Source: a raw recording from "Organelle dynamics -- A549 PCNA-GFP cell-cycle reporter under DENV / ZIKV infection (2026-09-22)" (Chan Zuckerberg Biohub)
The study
Live A549 human lung adenocarcinoma cells, endogenously tagged with PCNA-GFP, were left uninfected (well C2) or infected with dengue virus (C3) or Zika virus (C4) at MOI 5, 28 fields per condition. They were seeded at 70,000 cells per well and imaged in 3D on the mantis label-free and light-sheet microscope. The collection follows a cell-cycle reporter during infection.

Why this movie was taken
It is one dengue field (well C3) of many, not chosen for what it shows, so it may be uneventful. Left panel: fluorescence, white = PCNA, a reporter of DNA replication foci (S phase). Right panel: label-free phase of the same field, one plane. No channel reports which cells are infected. 91 frames, 30 min apart, from 3 h to 48 h after infection, so virus was added before the first frame; 0.227 µm per pixel. The fluorescence is a projection that may not span the cells' whole depth, reduced in size and shown with gamma 0.55 and fixed contrast; the brightest parts can saturate. Bleaching, drift and focus are not corrected. Fields of one well can overlap.

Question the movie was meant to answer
How do PCNA signal, cell-cycle state and cell appearance behave over time in a dengue-exposed culture, compared with uninfected and Zika-exposed wells?

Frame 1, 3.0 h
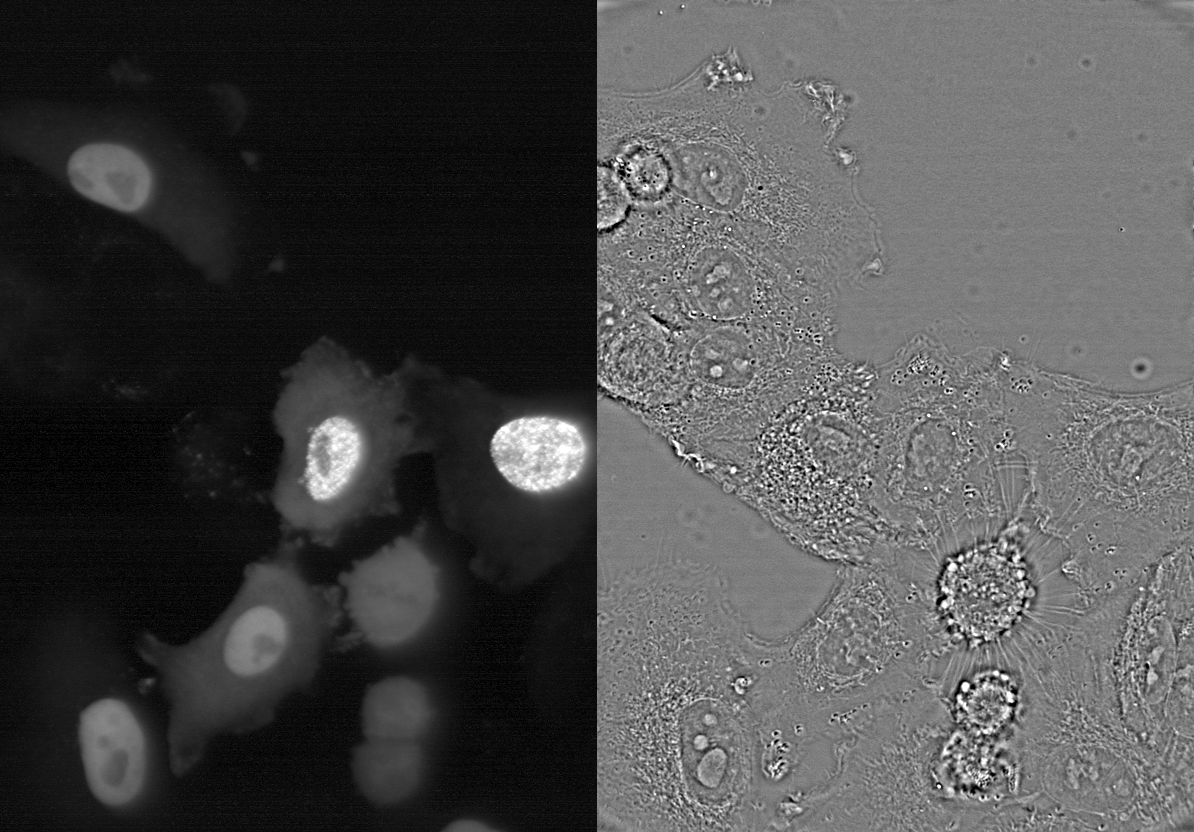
These A549 lung carcinoma cells carry GFP on their own PCNA, the sliding clamp that encircles DNA and holds polymerases on the template. In S phase, PCNA gathers into foci at active replication sites. In G1 and G2 it is diffuse in the nucleus, and when the nuclear envelope breaks down at mitosis it spreads through the whole cell. Dengue is a cytoplasmic RNA virus that replicates on remodelled ER membranes. The experiment asks whether exposure alters cell cycling or survival, although nothing here marks which cells are infected.

At 3 h the culture is cycling asynchronously. Two nuclei are in S phase, packed with bright PCNA foci, while several others hold diffuse PCNA excluded from the nucleoli, so they are in G1 or G2. A rounded cell tethered by retraction fibres has PCNA throughout and no nuclear boundary, as expected in mitosis; a faint darker band may be its chromosome plate. The rounded pair beside it is probably finishing division. Several spread cells visible in phase show almost no PCNA, perhaps because they are untagged or express little of it.

Most cells are flat, with intact nuclei and clear nucleoli. In other work, dengue at this stage is only entering and beginning translation, so this is effectively a baseline.

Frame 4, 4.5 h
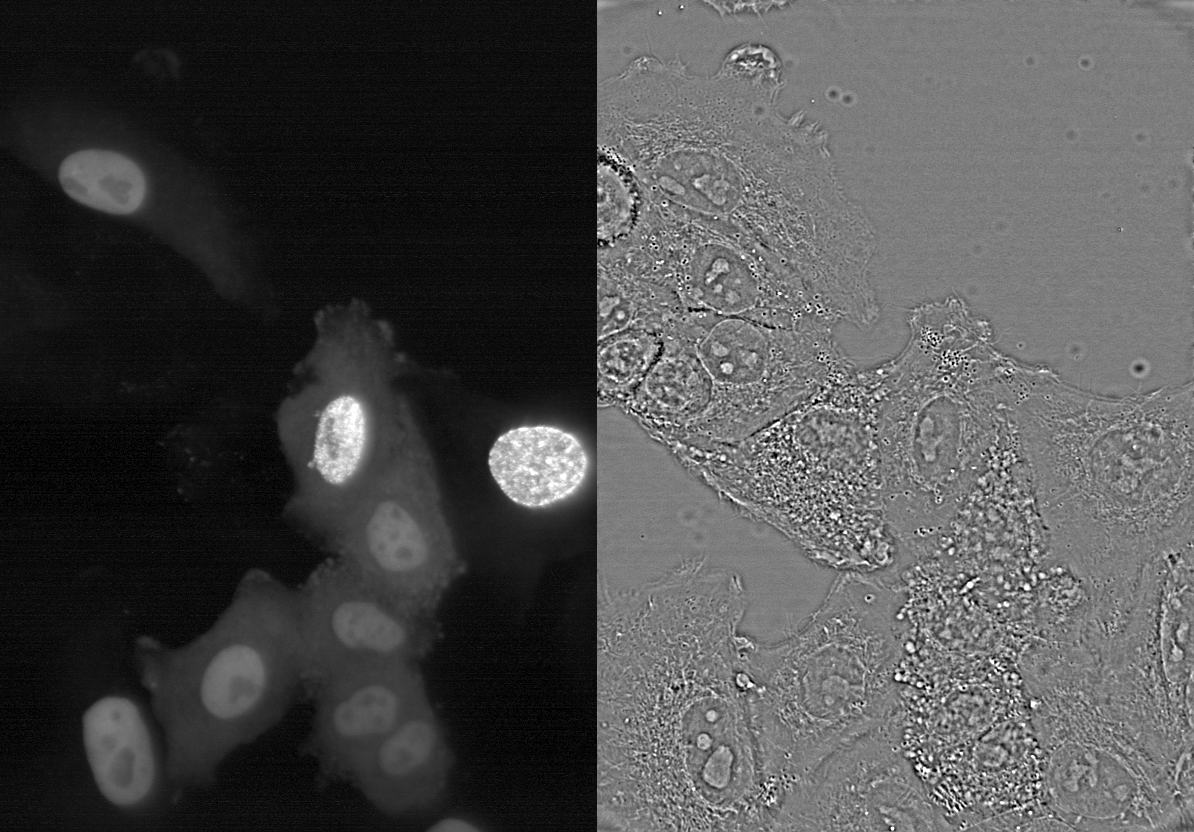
Mitosis is running to completion, with no visible sign of dengue interfering. The rounded cell with the faint dark band divided by 3.5 h, confirming metaphase. Its two daughters came down blebbing, and one regained a PCNA-rich nucleus slightly ahead of the other. By 4 h both nuclei were distinct and diffuse, as expected once new envelopes form and nuclear import resumes. Several small PCNA-poor spots in these nuclei are probably reassembling nucleoli. The pair below also re-formed nuclei and flattened, so all four cells are now in early G1, still granular in phase as they respread.

A PCNA-dim cell in the upper cluster rounded up by 3.5 h and was two flattening daughters by 4.5 h, so dim cells are cycling too.

Both S-phase nuclei keep their foci, as expected since S phase lasts many hours. In the larger one, foci now line the nuclear rim more clearly, perhaps as replication moves into peripheral heterochromatin.

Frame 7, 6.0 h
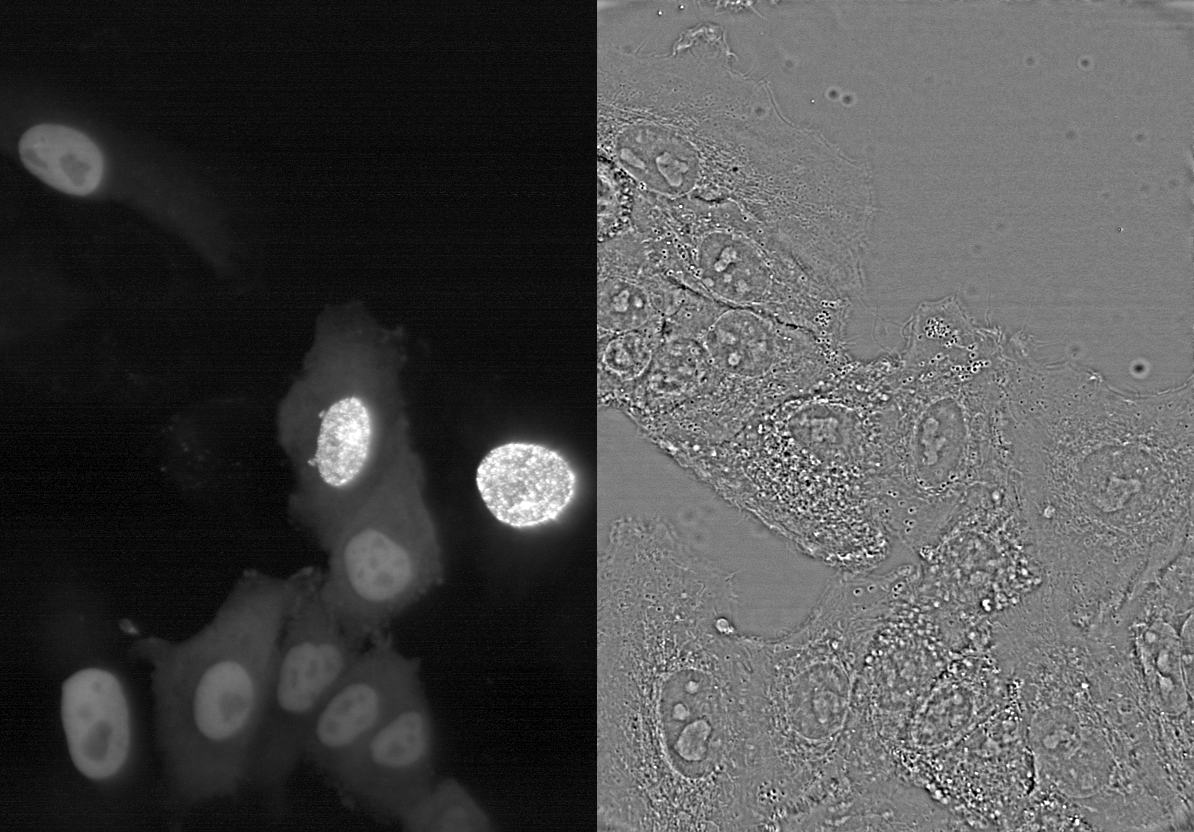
The newborn cells are settling into G1, rebuilding their nuclei and separating. The daughter beside the smaller S-phase nucleus broadens its nucleus, probably through continued import and chromatin decompaction, and its PCNA stays diffuse, so it is not yet replicating DNA. Its sister crawls away, and a gap opens between them as the cells respread, although they remain granular in phase. The PCNA-dim daughters in the upper cluster also flatten.

At the lower edge, a rounded cell with diffuse PCNA throughout comes partly into view at 5 h, then looks lower and dimmer by 6 h. It may be another cell leaving mitosis, but too little is visible to be sure.

Both S-phase nuclei remain packed with foci, and the larger keeps its bright rim, so neither has finished replication. Small PCNA-positive buds persist beside the smaller nucleus, perhaps nuclear blebs or micronuclei, which are common in cancer lines. No dengue-specific damage is apparent.

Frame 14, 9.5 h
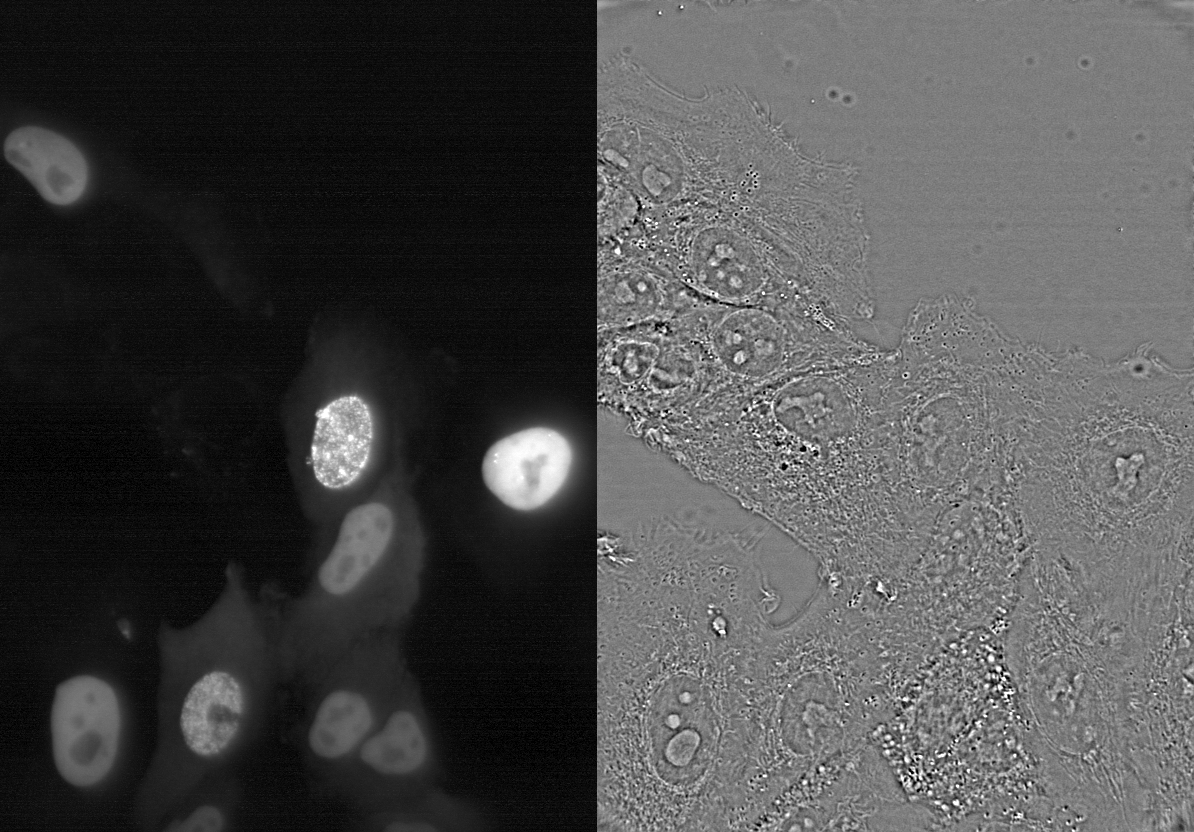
The culture keeps moving through the cell cycle: one cell finishes replicating its DNA as another starts. In the larger S-phase nucleus, the fine foci and bright rim give way by 8 h to fewer, coarser foci, the late-S pattern in which large heterochromatin blocks replicate last. Only scattered large foci remain at 9 h. By 9.5 h PCNA is almost uniformly diffuse around a dark nucleolus, so clamps have been unloaded and the cell has entered G2. This supports the earlier reading of peripheral, mid-S replication.

The spread cell at lower left enters S abruptly: its diffuse PCNA becomes many small foci by 6.5 h as origins fire and clamps load. It was therefore in late G1. The smaller S-phase nucleus keeps its foci and now shows a clearer rim, probably mid-S.

The newborn daughters still in view remain diffuse, in G1. One stays strongly granular in phase, but without an infection marker that cannot be assigned to dengue.

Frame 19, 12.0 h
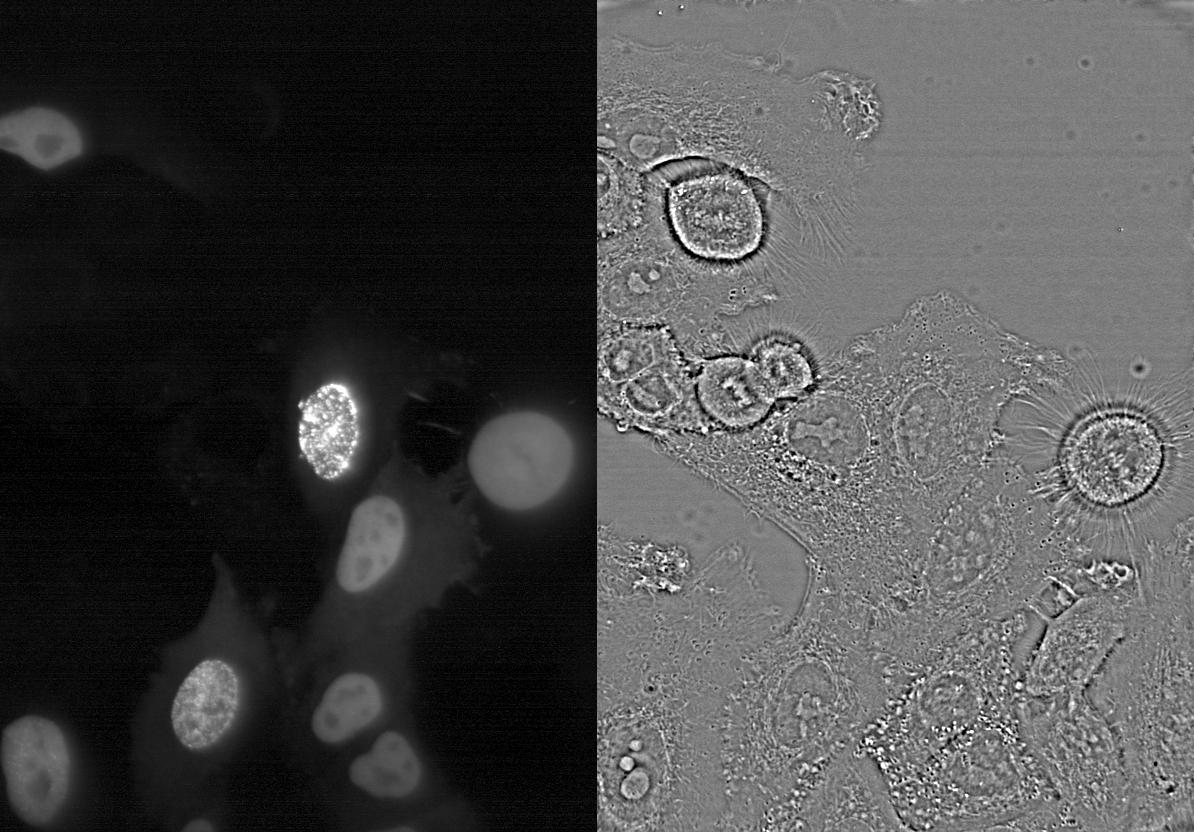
Several cells now enter or pass through mitosis, so dengue exposure has not stopped cells here from dividing. The bright cell that finished replication keeps an intact nucleus until 11.5 h. By 12 h it has rounded onto retraction fibres and its PCNA fills the whole cell: the envelope has broken down, diluting the nuclear pool. A few last foci at the nuclear edge at 9.5 h suggest it was just leaving S then, so G2 lasted roughly 2 h.

Three PCNA-dim cells also divide or prepare to. The lower-right one loses its nucleoli by 11 h, divides around 11.5 h and is respreading as blebbing daughters by 12 h. In the upper cluster, one is rounded with a probable metaphase plate, and another is pinched in two, probably in cytokinesis.

The smaller S-phase nucleus shifts to coarser, brighter foci, approaching late S, while the lower-left one keeps fine foci. The large nucleus at the lower-left edge turns mottled, perhaps starting S. The neighbouring G1 daughter spreads into space vacated by the rounded cell.

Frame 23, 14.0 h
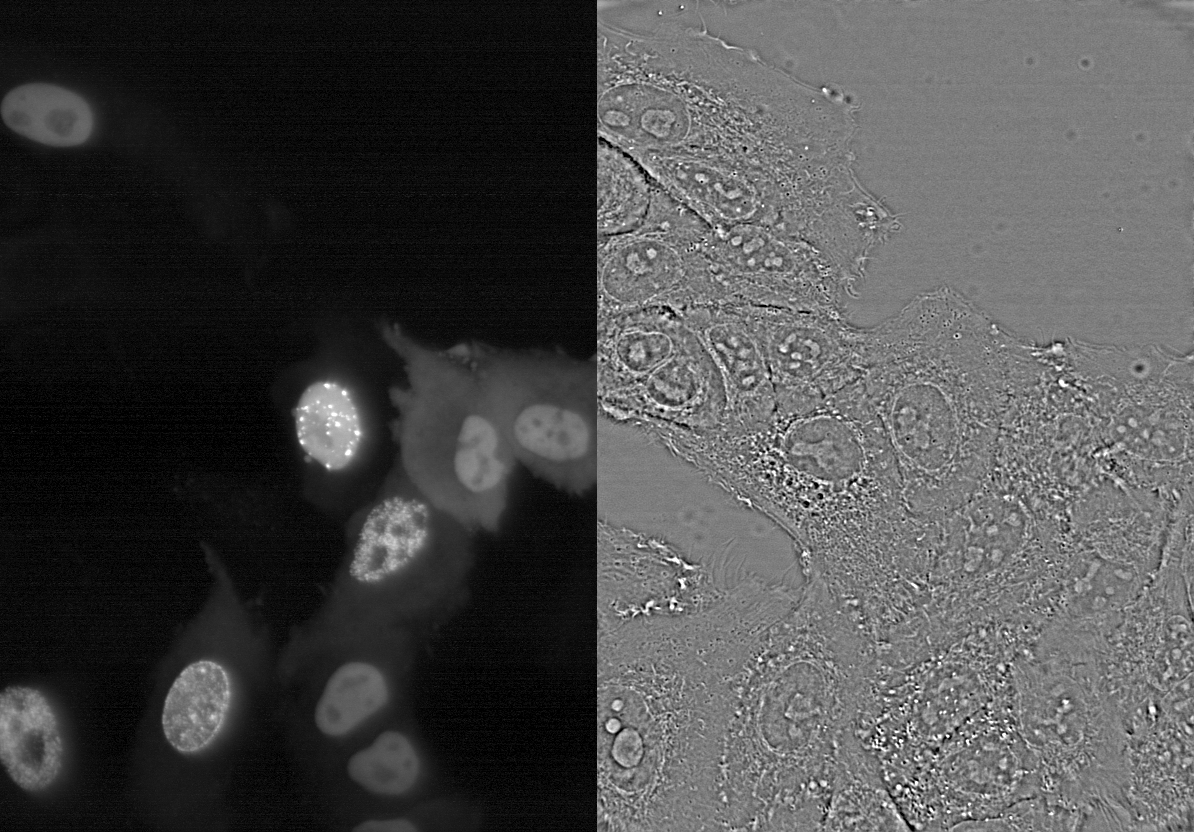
The cycle keeps turning: mitoses finish, and a new round of replication begins. The bright cell that was rounded at 12 h is two blebbing daughters by 12.5 h, with faint nuclei already regaining PCNA. Import then sharpens those nuclei, but considerable PCNA remains in the cytoplasm at 14 h. The PCNA-dim mitotic cells in the upper cluster flatten into daughters with several small nucleoli, and another dim cell at the right edge rounds and divides by about 13 h.

The daughter next to the smaller S-phase nucleus loads PCNA into many fine foci between 12.5 and 13 h. If it was born at 3.5 h, its G1 lasted about 9 h. The lower-left edge nucleus also becomes clearly focal, confirming S entry.

Its neighbour, in S since 6.5 h, gains a peripheral rim, probably mid-S. The smaller S-phase nucleus abruptly drops from dense, coarse foci to scattered spots over diffuse PCNA at 14 h: replication is nearly finished, after at least 11 h. Dengue exposure has not visibly blocked S entry or division.

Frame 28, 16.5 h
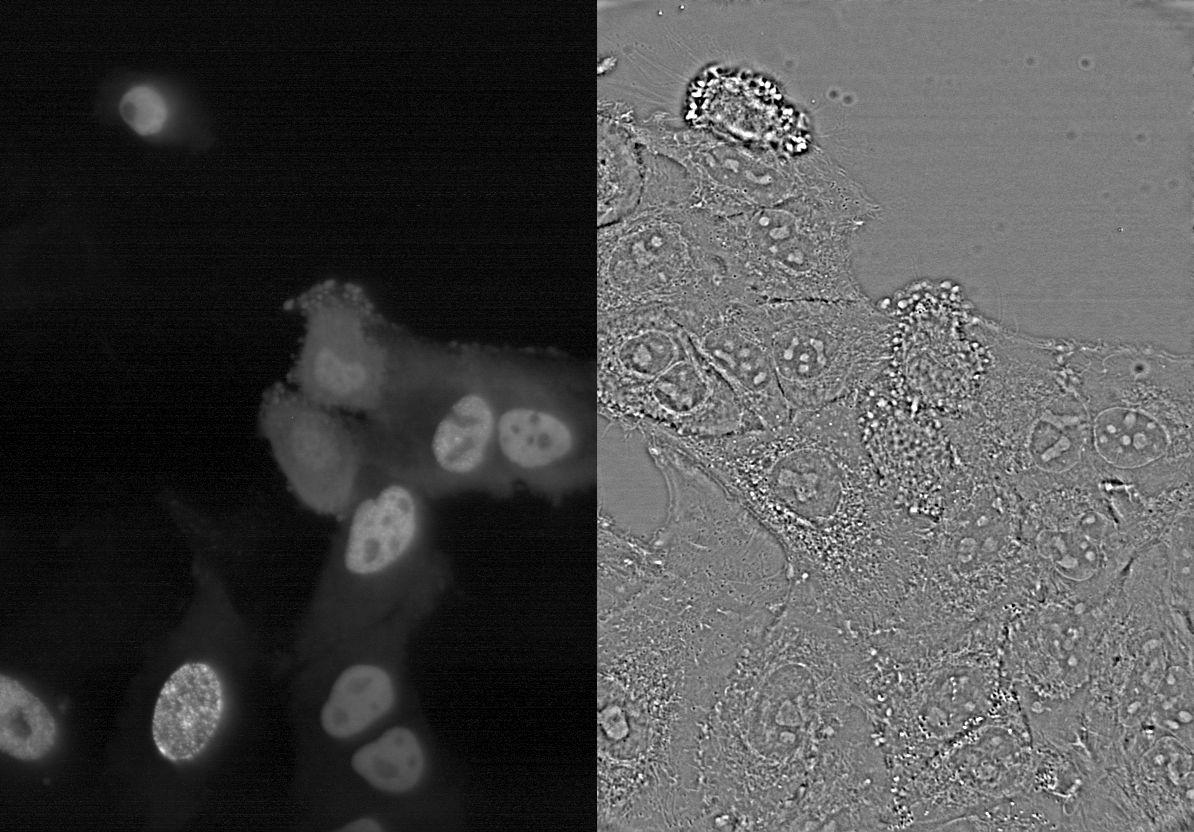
One cell runs from the end of S phase through division, while another collapses in a way that does not look like mitosis. In the smaller former S-phase nucleus, the last PCNA foci vanish by 14.5 h as clamps unload. Its nucleus stays intact until 15.5 h, so G2 lasts only about 1.5 h. By 16 h its envelope has broken down, and PCNA fills a rounded cell on retraction fibres. By 16.5 h two blebbing daughters are re-forming faint nuclei.

The upper PCNA-positive cell, flat at 15.5 h, pulls in abruptly by 16 h, becoming rough and refractile. Its nucleus shrinks and rounds, but still holds PCNA around a dark nucleolus, so the envelope has probably not broken down. Early death or stress-induced detachment is likely. Dengue could contribute, but infection is unmarked and cultures lose occasional cells anyway.

The lower-left S-phase nucleus brightens and its foci coarsen. The daughter that began S near 13 h loses most of its foci by 16 h while nuclei beside it stay sharp, so focus is not the cause. Three hours is too short to finish; its replication has probably stalled or passed into fine foci that cannot be resolved here. One daughter of the 12.5 h division shows its first PCNA specks at 16.5 h, about 4 h after birth, so it is already starting S.

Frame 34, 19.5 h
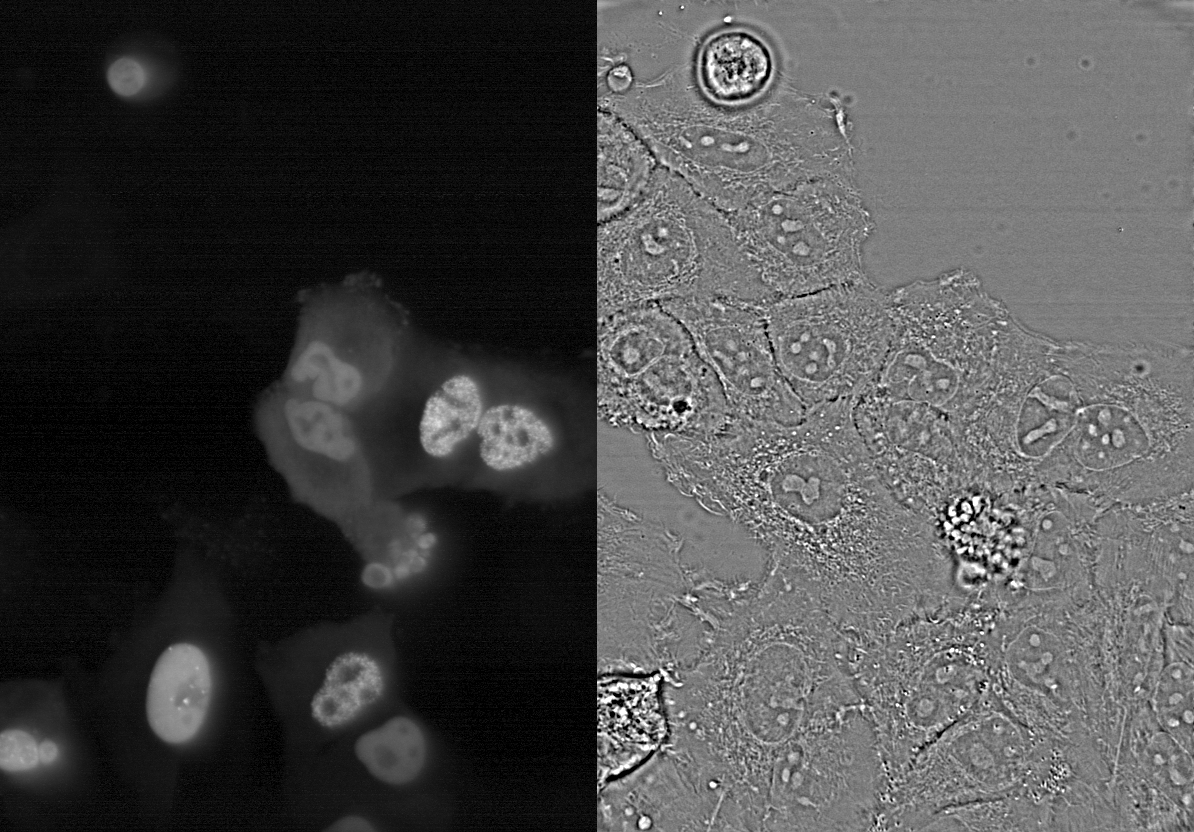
Two PCNA-positive cells now break apart, each about 6 h after entering S phase. At the lower-left edge, PCNA splits into bright lobes and buds by 18 h as the cell turns rough and shrinks. The daughter that began S near 13 h regains foci by 17.5 h, so its earlier loss was not the end of replication. By 19 h it has collapsed, and by 19.5 h PCNA lies in rounded blebs, as expected in apoptosis. Dengue or replication stress could contribute, but neither can be assigned here. The upper cell stays rounded with a small nucleus and never divides, supporting death over mitosis.

Cycling continues around them. The cell in S since 6.5 h develops very coarse late-S foci by 19 h, then unloads nearly all its clamps within 30 min, ending roughly 13 h of replication. The two right-hand nuclei are the daughters born at 12.5 h; both become focal by 17 to 17.5 h, after an unusually short G1 of about 4 to 5 h. The lower nucleus enters S around 18 h, about 15 h after the division that was finishing at 3 h, while its sister stays diffuse. G1 length thus varies at least threefold among neighbours. The 16.5 h daughters flatten, their nuclei concentrating PCNA.

